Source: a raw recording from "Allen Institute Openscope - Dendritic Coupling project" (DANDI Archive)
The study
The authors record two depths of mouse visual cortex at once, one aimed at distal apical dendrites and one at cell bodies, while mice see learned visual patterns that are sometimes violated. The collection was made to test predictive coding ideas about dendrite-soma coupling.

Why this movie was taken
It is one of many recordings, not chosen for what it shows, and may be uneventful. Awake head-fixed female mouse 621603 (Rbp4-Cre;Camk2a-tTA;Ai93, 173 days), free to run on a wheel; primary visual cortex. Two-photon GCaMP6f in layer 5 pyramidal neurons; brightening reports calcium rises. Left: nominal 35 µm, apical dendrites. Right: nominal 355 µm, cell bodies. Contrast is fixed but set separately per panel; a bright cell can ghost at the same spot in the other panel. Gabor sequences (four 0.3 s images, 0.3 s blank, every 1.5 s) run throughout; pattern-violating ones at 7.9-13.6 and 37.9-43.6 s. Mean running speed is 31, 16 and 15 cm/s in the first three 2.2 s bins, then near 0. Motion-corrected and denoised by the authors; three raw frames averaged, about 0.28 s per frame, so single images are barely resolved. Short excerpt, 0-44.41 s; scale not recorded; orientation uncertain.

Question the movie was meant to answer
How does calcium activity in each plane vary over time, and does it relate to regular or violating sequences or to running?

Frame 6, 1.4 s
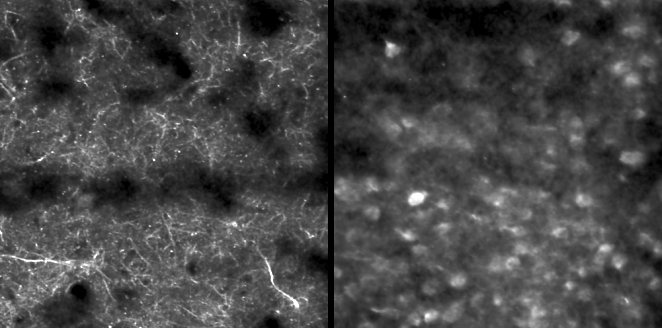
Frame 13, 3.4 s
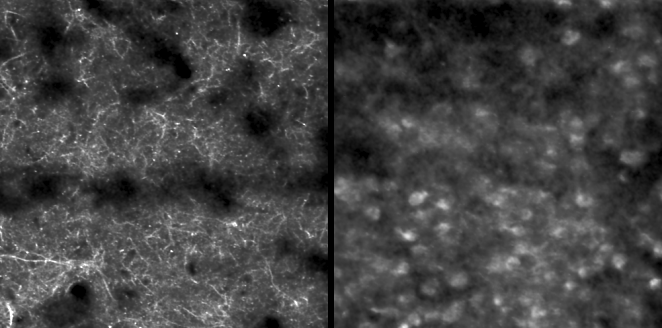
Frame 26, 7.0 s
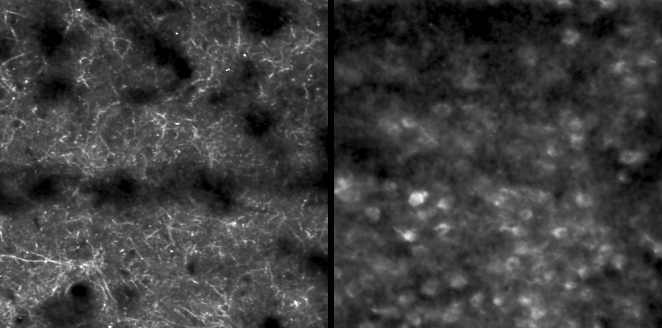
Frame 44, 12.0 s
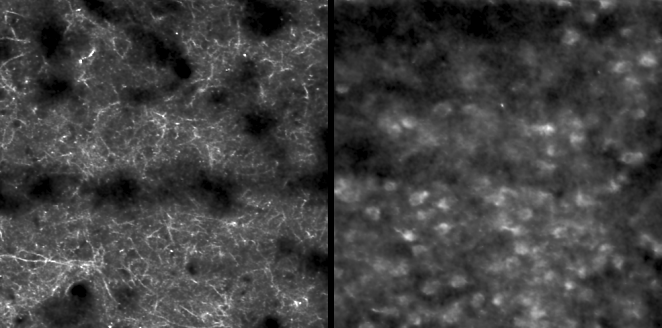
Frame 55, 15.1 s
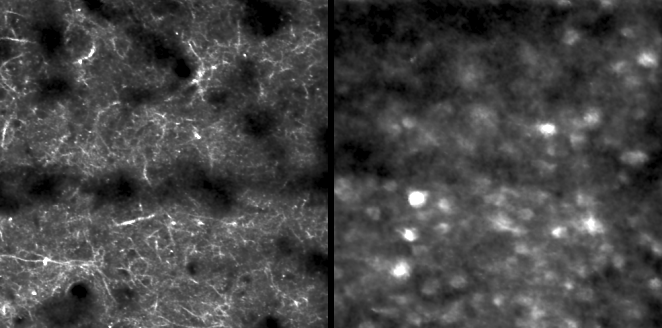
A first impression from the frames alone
Widely separated dendrites activate together twice, about 22 s apart. The frames show stem, fork and curved process rising together at 1.1-1.4 s and again at 23.7-24.0 s, then decaying together, while most dendrites between them stay dim. The first event comes during running and the second at rest, both with regular sequences. Sibling tuft branches of layer 5 neurons are usually co-active, so one very wide tuft is a plausible inference. Two neurons that repeatedly share drive would be equally interesting.

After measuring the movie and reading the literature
Distant dendrites light together twice, very unequally
In mouse visual cortex, two dendrite groups on opposite sides of the image peaked in the same frame twice, 22.6 seconds apart, but one side was only faintly active the first time and chance was not excluded, so it is unproven that they belong to one nerve cell.

First, what could not be tested: whether the two sides share a trunk, and whether they pair over the full session. This clip is 480 of 42277 raw frames, and chance was not excluded.

Two dendritic structures in superficial visual cortex do light up together twice. A long stem with a forked end on one side and a curved process about 243 pixels away (centre to centre) both peak in frames 6 and 87, in 2 of 2 stem events and 2 of 3 curved-process events. Onsets agree to one frame, though the stem may begin slightly earlier the second time. Motion does not explain it: image shift is at most 0.05 pixel and other bright static structures do not rise as a group. Three-frame averaging could still hide lags under 0.28 s, and denoising may distort the weak first stem event.

The first reader's picture of three segments rising alike is wrong for the first event. Clipping at 24.0 s hides the difference. In pixels that never clip, the curved process at 1.4 s reaches 48-88% of its size at 24.0 s, while stem and fork reach 5-21%. The curved process has a third, smaller event at 17.9 s with at most a trace in the stem. So there is one strong joint event, one lopsided one and one nearly solo one.

The ordinary explanation is a single wide layer 5 tuft. Reconstructed tufts in awake mouse visual cortex show correlations near 0.92 between branches, and small events drop out distally (PMC6974354). The lopsided event fits less well. It is not decisive, however: two halves of one continuous process change their relative size at least fourfold in 10 of 63 control cases. Two neurons would also explain it. Searching the whole field, a pair this good arises in 21-28% of shuffles, or 9% after merging related segments. I put one tuft at about 50% and two neurons at about 45%; this is a judgement, and neither is shown.

Repetition elsewhere depends on the counting. Such pairs exceed shuffle in 2 of 5 other movies when every segment counts, and in 0 of 3 re-tested after merging. This pair is outside or cut off in the same mouse's other recordings. Running at the first event and rest at the second are one example each and support no claim.

Neither the record nor the related passages read report this pair. The general phenomenon is known, and others warn that correlated segments may be one cell or two. A structural stack and unclipped full-session traces would decide.

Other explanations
1) Two neurons coinciding by chance or shared input: about 45%.
FOR: changing amplitude ratio; 1 of 3 curved events nearly solo; other structures join only at 24.0 s. Field-wide, the field holds 1 far pair with two exact coincidences; shuffles give at least one in 28% (circular) or 21% (permutation) of runs with 83 segments, and 8.9% with 39 merged units, 595 far pairs. With a +/-1 frame window 6 pairs against null 2.75, 95th percentile 6. None is significant.
AGAINST: identical peak frames, and these are the two largest responding areas in frame 87.
2) Population-wide activation as sole cause: under 5%. The busiest frame, 55 (17 segment peaks), recruits neither fork nor curved process, and at most 5.6 SD in part of the stem; frame 87 has 7.
3) Motion, focus, averaging or denoiser artefact: about 3% for the weak stem rise at 1.4 s, essentially excluded at 24.0 s. Three-frame averaging hides lags under 0.28 s and can make separate events look simultaneous; denoising may distort small amplitudes.
4) Inter-plane crosstalk as source: rejected; the signal is sharper and stronger in the left panel and the right-panel stem is its ghost.
5) Soma at right-panel (167,262) as common parent: unsupported. It rises at 24.0 s but peaks at 0.6 and 2.5 s, not 1.4 s.

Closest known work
Nearest: PMC6974354 (opened in part), L5 tuft branches, awake mouse V1, GCaMP6f. Same: separated branches co-activate, at rest and running; small events drop out distally. Differs: cells reconstructed to a common trunk; here identity is unknown. Left as new: only an unproven, lopsided event (1 of 2 joint events).
PMC11677229 (opened in part): L5 tufts in barrel cortex grouped by correlated pixels, over 100 um; the authors warn that correlated tufts may be wrongly merged, the same ambiguity.
PMC10192216 (opened in part): same programme's earlier dataset; segments correlated above 0.8 could be merged.
PMC6727359 (opened in part): visual cortex L5 morphology; passages read gave no tuft width.
PMC8979587 (abstract only): branch-specific failure of spike-evoked calcium in L2/3 cells; related, different cell type.
PMC10860604 (opened in part): not reported in the passages read.

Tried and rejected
Display brightness as amplitude: rejected, 31-57% of stem, fork and curved pixels clip at frame 87. Whole-clip correlation (0.90) as evidence for one cell: driven by two events. Same-mouse recordings as a repeat: stem outside or cut off. Ghost amplitude: the left stem ghost agrees (0.005 against 0.33), but the right stem ghost is too noisy to use (0.007, sd 0.006, against 0.135) and the curved halves disagree, so it is weak support only. Exact-frame count in this movie (4 pairs against 0.38): the same relation counted four times; collapsed, p=0.21-0.28 or 0.089. Ratio change as proof of two cells: rejected, same-process halves reach 4-fold in 10 of 63 cases (2/17, 0/14, 7/31, 1/1), and far pairs elsewhere range 1.03-6 fold. No statement about stimulus or running is possible from two events.

